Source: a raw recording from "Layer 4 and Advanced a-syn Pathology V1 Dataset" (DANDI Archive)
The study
Alpha-synuclein preformed fibrils, which seed Lewy-like aggregates, were injected into mouse primary visual cortex (V1), and neuronal calcium was imaged there in vivo: layer 4 in Scnn1a-Cre:GCaMP8s mice at 3-6 months, and an advanced stage in Thy1-jRGECO1a mice at 11 months or later.

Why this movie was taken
One of many runs (visual stimulation or spontaneous) collected to follow activity. Live mouse 1780, V1, 400 um deep, 3 months after injection; the file does not say whether it got fibrils or was a control. Two-photon GCaMP8s, mainly in layer 4 excitatory neurons, brightens when they fire; it does not label aggregates. Left: fluorescence, fixed contrast. Right: same field, dF/F above each pixel's 30th percentile, black 0% to white +86%; fine speckle is noise, embossed edges are motion. "DG" is read as drifting gratings; stimulus times and directions are not stored. The clip is 59.6 s (150 frames) from raw frames 482-1081 of 1500, recorded at 10 Hz, 4 averaged per frame (0.4 s), so faster events are blurred. Frames rigidly aligned (largest shift 2 px) and smoothed; bleaching not corrected. Scale not recorded; orientation may be rotated or mirrored.

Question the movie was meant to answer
Which labelled cells, if any, change in fluorescence during the run, when, and are changes isolated or shared across the field?

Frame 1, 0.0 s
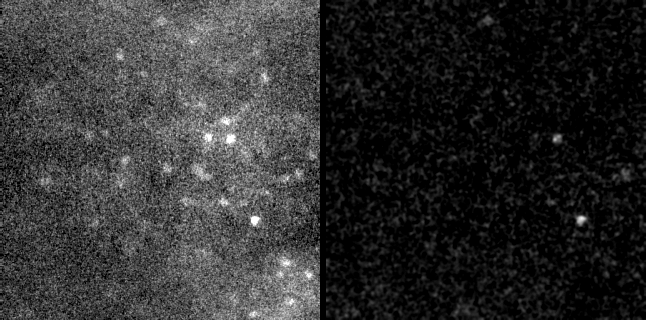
Layer 4 of mouse primary visual cortex is the main thalamic entry point: excitatory neurons there take input from the visual thalamus, excite one another locally, are held in check by inhibitory interneurons, and pass activity on, chiefly to layer 2/3. When a labelled neuron spikes, calcium enters through voltage-gated channels and binds GCaMP8s, so somatic brightness follows recent firing. In other mice about 90% of layer 4 neurons responded to at least some gratings, more strongly to a preferred orientation or direction [PMC7092962], so each stimulus should drive some cells much harder than others. The run asks which cells fire and whether they do so alone or together, in a study of whether seeded alpha-synuclein pathology alters that activity. This animal's treatment is unknown, and aggregates are invisible here.

At the start few somata are strongly active. A few dozen at most stand out from hazy fluorescence, probably neuropil and out-of-focus cells. Only two are clearly above their own baselines: the lower-right one of three bright neighbours in the central cluster, and the brightest active soma, which lies well below it, between the cluster and a lower-right group. The other two cluster members are bright but barely elevated, so their brightness probably reflects expression or resting calcium rather than current firing. Two fainter rises, near the top and right edges, are tentative. Strong somatic activity is therefore sparse; one moment cannot show whether the haze is itself raised.

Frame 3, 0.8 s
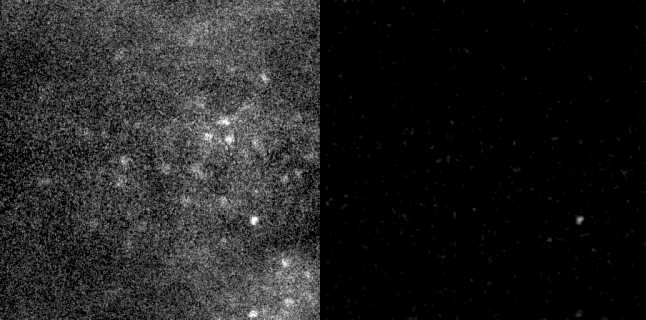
Both active neurons keep most of their calcium signal while the tissue around them dims. Relative to neighbouring tissue, the brightest soma below the cluster stays about 40% above its usual level from 0.0 to 0.8 s, and the cluster's lower-right neuron about 20%. Each dims in absolute terms, but mostly because the whole field does. Continued spiking at a lower rate or slow clearing of a larger calcium load could both hold the signal up, so neither cell can be said to have stopped. A soma at the bottom edge shows a faint rise that remains tentative.

The haze and many other somata fall by roughly a tenth over the same interval, mostly in the first 0.4 s. The start therefore carried a weak field-wide elevation beneath the two active cells. It could be the tail of shared neuropil activity, since axons and dendrites pool input from many neurons. A slight focal shift could also dim everything, and the thin process beside the upper cluster cell looks sharper now, so the shared fall isn't firm evidence of network silencing.

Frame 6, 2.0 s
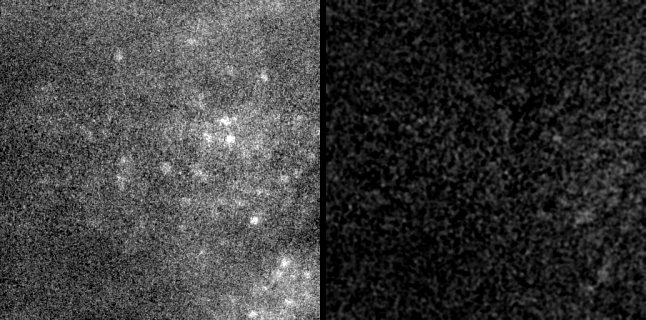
Firing in both initially active neurons is probably waning. Relative to the tissue around it, the brightest soma below the central cluster falls from about 40% above its usual level at 0.8 s to about 15% at 2.0 s, and the cluster's lower-right neuron from about 20% to 10%. Such slow declines fit calcium clearing after a large load, perhaps with a few late spikes.

Meanwhile a diffuse rise begins toward the right side at 1.2 s, spreads across the field by 1.6 s and persists, still strongest on the right. It lifts the tissue by nearly a fifth, and few somata stand out within it, so this is not strong firing by many labelled cells. Shared neuropil input, from a grating or a change in arousal, could do this, but stimulus times are unknown. A small focal shift is another possibility, because the thin process beside the upper cluster cell fades and leaves a dark trace in dF/F as the haze rises. A faint soma emerging among the bright cells at lower right could likewise be firing or moving into focus.

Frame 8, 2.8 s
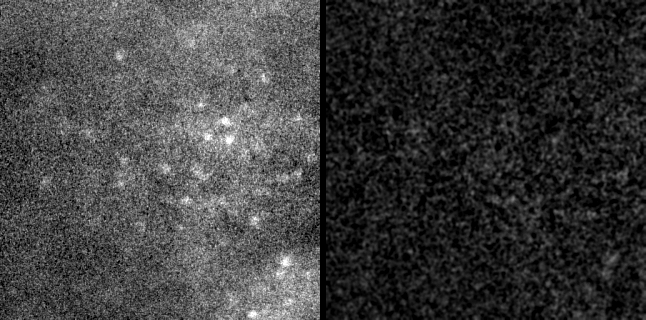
The brightest soma at the start has probably stopped firing. By 2.8 s its GCaMP8s signal no longer stands out from the tissue around it, completing a slow decline that fits calcium clearing. The cluster's lower-right neuron still carries a modest excess of about 10% over its surroundings, so weak firing or incomplete clearing continues there. No new soma shows a clear, transient-sized rise.

The diffuse elevation does not fade in this interval. It becomes more even: the left and middle of the field brighten by 2.4 s to match the right, and all three stay up at 2.8 s. A shared signal that starts on one side and then fills the field would fit neuropil input reaching most of the tissue, though a change in arousal or a small tissue shift could also contribute.

At lower right, a faint elevation persists but seems to move from smaller somata toward a brighter neighbour. That could be weak firing in one cell after another, but a small tissue shift fits as well.

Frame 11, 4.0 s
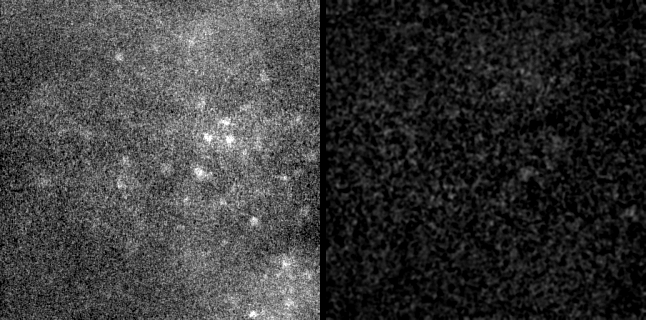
One of two touching somata just below and to the left of the central cluster probably fires a few spikes. By 4.0 s it has a small, compact GCaMP8s rise, about 20% above its surroundings, that remains while the haze begins to fall. It is not the cell that was brightest at the start: that neuron lies farther down, stays close to its usual level and shows no restart. The rise appears in a single 0.4 s sample, so it is weak evidence for firing.

The diffuse elevation continues rather than starting afresh. It climbs to its highest level so far at 3.6 s and is evenly spread, then begins to drop at 4.0 s, fastest on the right. It has now lasted about 2.4 s, which would suit a sustained drive to the neuropil, such as a grating, better than a brief twitch of the tissue. No group of somata fires with it.

Within the cluster, the upper cell looks dim against its surroundings while its lower-right neighbour keeps a slight excess, as if each neuron follows its own course beneath the shared signal.

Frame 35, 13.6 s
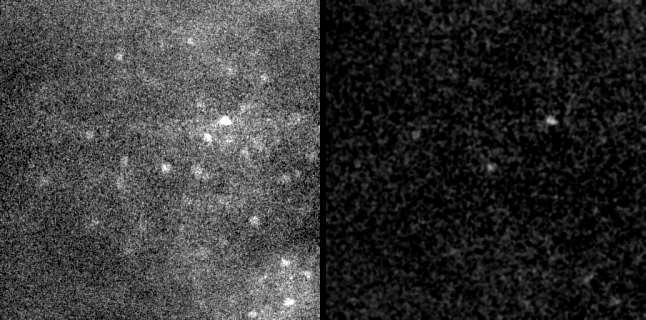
The upper neuron of the central cluster has probably begun firing, largely on its own. Its GCaMP8s signal, below the surrounding haze until about 11 s, pulls ahead from 11.6 s and climbs to a compact dF/F peak at 13.6 s, as expected if repeated spikes add calcium faster than the cell clears it. It did not share the haze, so its firing is not simply part of the diffuse signal.

A soma left of the touching pair below the cluster has been active for longer. It rises above its surroundings from about 8.4 s, has its largest dF/F near 10.8 s with the haze, and still stands out at 13.6 s. The cell that was brightest at the start gains weakly near 10 s. A soma low in the lower-right group rises at about 11.2 to 12.0 s, and a weaker rise at far left is tentative. The soma that brightened at 4.0 s did not stay active.

The diffuse signal falls between 4.0 and 4.8 s, recovers by 6 s, stays high with only a shallow dip near 8 s, peaks near 10.4 to 10.8 s and collapses between 11.6 and 12.0 s. Cells keep their sharpness as the tissue dims, so a loss of shared neuropil activity fits better than a change of focus.

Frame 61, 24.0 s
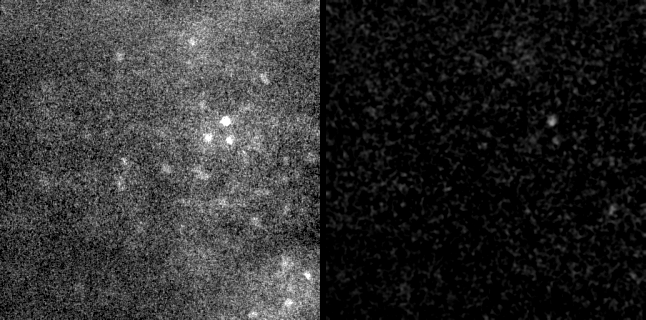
The upper neuron of the central cluster has probably fired in a second bout, and several other cells have taken turns. Its GCaMP8s signal sinks into the background by 16.4 to 18.4 s, climbs above it from about 19.2 to 20 s and is strongest between 22.4 and 23.6 s. At 24.0 s its rise remains compact while the haze drops sharply, so the haze alone cannot explain it. Repeated activation by a preferred stimulus is possible, but so is spontaneous firing.

A faint soma far down at lower left jumps at 18.0 s to a dF/F of about 50% against 18% around it, then decays over the next second or so, the clearest new transient here. The soma left of the touching pair keeps returning, with peaks near 18.8 and 21 s, and subsides after 22 s. The lower-right edge cell rises at 20.8 s and stays up to about 24 s, a sustained response. The soma low in the lower-right group rises again near 15.6 s.

The diffuse signal falls near 12, 16, 20 and 24 s and recovers each time. A regular 4 s rhythm with no matching loss of sharpness suits neuropil activity paced by a repeating stimulus better than random tissue movement, though the stimulus log is missing.

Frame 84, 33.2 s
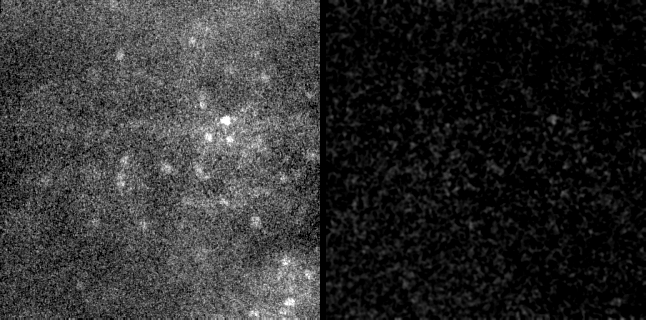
The cluster's upper neuron probably fires again rather than simply falling silent. Its GCaMP8s signal decays to a small residue by 24.8 to 25.6 s, then rises to a new peak at 27.6 to 28.0 s, about 50% dF/F against 17% or less around it. It stays modestly raised, with the process beside it, until about 30 s and is lost by 32.4 s, as expected once spiking stops and calcium clears. A small rise at 33.2 s is too weak to call another bout.

Other cells follow in ones and twos. A small soma between the cluster and the initially brightest cell is up from 28.0 to 29.2 s. The faint lower-left soma that fired at 18 s rises again to a peak at 30.0 s. A soma left and below the cluster is raised from 29.6 to 31.2 s, and one of the touching pair below the cluster peaks at 30.8 s. Their different start times suit separate cell responses better than one change of focus.

The diffuse signal falls from 24.0 s, recovers by about 26 s, dips only shallowly near 28 s and collapses again from 32.0 s, so the roughly 4 s rhythm continues with cycles of unequal depth. No group of neurons clearly fires together.

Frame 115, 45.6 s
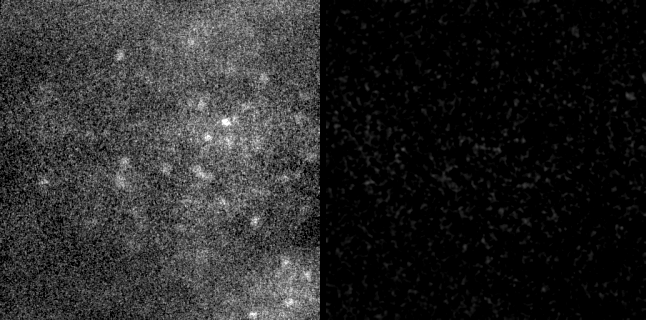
Several layer 4 neurons probably fire within about 2 s, the widest recruitment yet, but in a staggered order. The cell that was brightest at the start, between the cluster and the lower-right group, rises first, at 41.2 to 42.0 s. One of the touching pair below the cluster and a soma farther left and lower follow, both peaking at 42.8 s; the latter reaches nearly 60% dF/F. A soma near the left edge peaks at 43.6 s. The cluster's lower-right neuron rises from 42.8 s and stays compact at 44.0 s as the haze drops, when a soma at mid-left is also raised. The cells fit within one bright phase of the shared rhythm, so one grating reaching similarly tuned cells is plausible, as is spontaneous local activity.

Earlier, a small soma near the right edge produces the clearest isolated transient, rising at 35.2 s, holding about 40% above its surroundings to 36.8 s and returning weakly at 39.2 to 40.0 s. The cluster's upper neuron also fires twice more, peaking near 35.2 and 39.2 to 39.6 s.

The diffuse signal collapses between 43.6 and 45.2 s, then recovers. Cells keep their contrast as it falls, so a pause in shared neuropil drive fits better than movement. No cell stays clearly elevated at 45.6 s.

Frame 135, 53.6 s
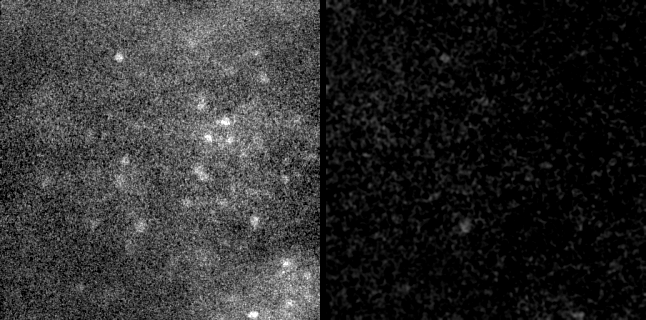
A neuron near the top of the field, well to the left of the central cluster, probably fires twice. Its GCaMP8s signal is raised from about 47.2 to 48.8 s, returns to its usual level, then jumps at 52.0 s to about 40% above its surroundings. It still holds more than 20% at 53.6 s, as expected for further spikes or slow calcium clearing. The jump coincides with a collapse of the haze but far exceeds it, and a faint trace below the cell at 52.0 s could be one of its processes.

The soma left and below the cluster that led the last group in size fires again at 47.2 s, more weakly at 51.2 s, and is raised once more by 53.6 s. These rises come about once per cycle of the shared signal, which could mean a response to successive gratings. Its apparent loss at 53.2 s is mostly the field dimming around it. The soma left of the touching pair rises alone near 46.4 s, and the bottom-edge soma rises from 52.4 s.

The diffuse signal falls near 48 and 52 s and recovers by 49.6 and about 54 s, again without recruiting many somata. Strong activity remains sparse and cell-specific beneath it.

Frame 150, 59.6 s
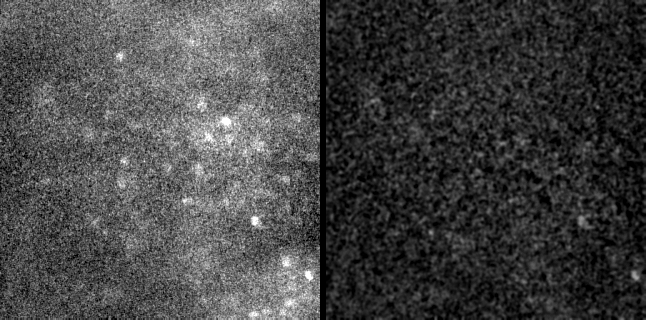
Two neurons probably fire as the clip ends: one at the lower-right edge, and the cell that was brightest at the start, which also led the group near 42 s. The edge cell's GCaMP8s signal begins rising by 59.2 s and reaches about 44% dF/F at 59.6 s against 11% around it; the other is moderately raised from about 58.8 s. The field brightens too, but both exceed it. Their decay is not recorded.

The neuron near the top holds about 25% above its surroundings until 55.6 s, then falls, long enough to suggest continued spiking rather than one brief burst. The soma left and below the cluster peaks at 54.0 s and fades by 56 s, consistent with calcium clearing, and a soma near the left edge rises weakly at 55.2 s. The cluster's upper cell brightens with its adjoining process at 58.8 to 59.2 s, which could be weak firing.

The diffuse signal drops between 55.6 and 56.0 s, on the same roughly 4 s schedule, recovers partly by 57.6 s, dips briefly at 58.0 s and returns. The regularity favours stimulus-paced neuropil activity over movement. Across the run, strong somatic activity stays sparse; without stimulus times or treatment, neither tuning nor pathology can be inferred.

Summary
Layer 4 excitatory neurons receive visual thalamic input and excite one another under local inhibition. GCaMP8s reports calcium entering as they spike, so a brief, compact rise in one soma marks probable firing. The central cluster's lower-right neuron and the bright soma well below it are active at 0.0 s, then decline relative to their surroundings over 2 to 4 s. The cluster's upper neuron, silent until about 11 s, becomes the most persistent cell, with peaks near 13.6, 22.4 to 23.6, 27.6, 35.2 and 39.2 to 39.6 s.

Other cells take turns: a soma left of the cluster from about 8 to 22 s, a faint lower-left soma at 18.0 and 30.0 s, the lower-right edge cell at 20.8 to 24 s and again at 59.6 s, and a small right-edge soma at 35.2 to 36.8 s. Five or so fire in sequence at 41.2 to 44.0 s, led by the soma that was bright at the start. A neuron near the top fires at 47 to 49 s and 52 to 55.6 s. Beneath all this, the whole field rises and falls about every 4 s.

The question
Largely answered. About a dozen labelled cells change clearly, mostly alone or a few at a time, with rises of roughly 20 to 45% over local tissue lasting about 1 to 4 s. The 41.2 to 44.0 s sequence is the widest recruitment, but it is staggered. At 45.6 s no soma clearly fires. The shared change swings the field by about a fifth. It scales with how brightly each region is labelled, and cells neither shift nor lose sharpness as it falls, so movement or stray screen light alone cannot explain it. Neuropil activity is the best explanation, though it is not proved. Without stimulus times or treatment, the movie shows neither tuning nor pathology.

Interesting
1. The shared signal repeats every 4.0 s. Falls start near 0, 4, 12, 16, 20, 24, 32, 36, 44, 48, 52 and 56 s, are shallow near 8, 28 and 40 s, and there is an extra one near 58 s. The same 4 s component appears in four other grating runs of this dataset, including one from this mouse, but not in a spontaneous run from this mouse. A grating cycle driving neuropil is therefore likely; in layer 2/3, neuropil answers gratings more reliably than nearby cells do [PMC5519560]. Confidence is high for the rhythm and its link to the grating protocol, moderate for neuropil as the source. Test with stimulus logs, a calcium-insensitive fluorophore and pupil tracking, because arousal could also follow the screen.

2. Some cells fire about once per cycle for several cycles. The soma left and below the cluster rises near 42.8, 47.2, 51.2 and 54.0 s, and the upper cluster neuron peaks late in the cycles near 23.6, 27.6, 35.2 and 39.6 s. Broadly tuned responses to successive gratings or a slow change in arousal could explain it. Confidence is moderate for the rises, low for the cause. Repeat known directions many times and compare responses by direction.

3. The staggered rises at 41.2 to 44.0 s fall within one cycle and could reflect shared tuning with different delays, or local recurrent excitation. Confidence is low. Look for the same order across trials at the full 10 Hz, then stimulate the first cell optogenetically.

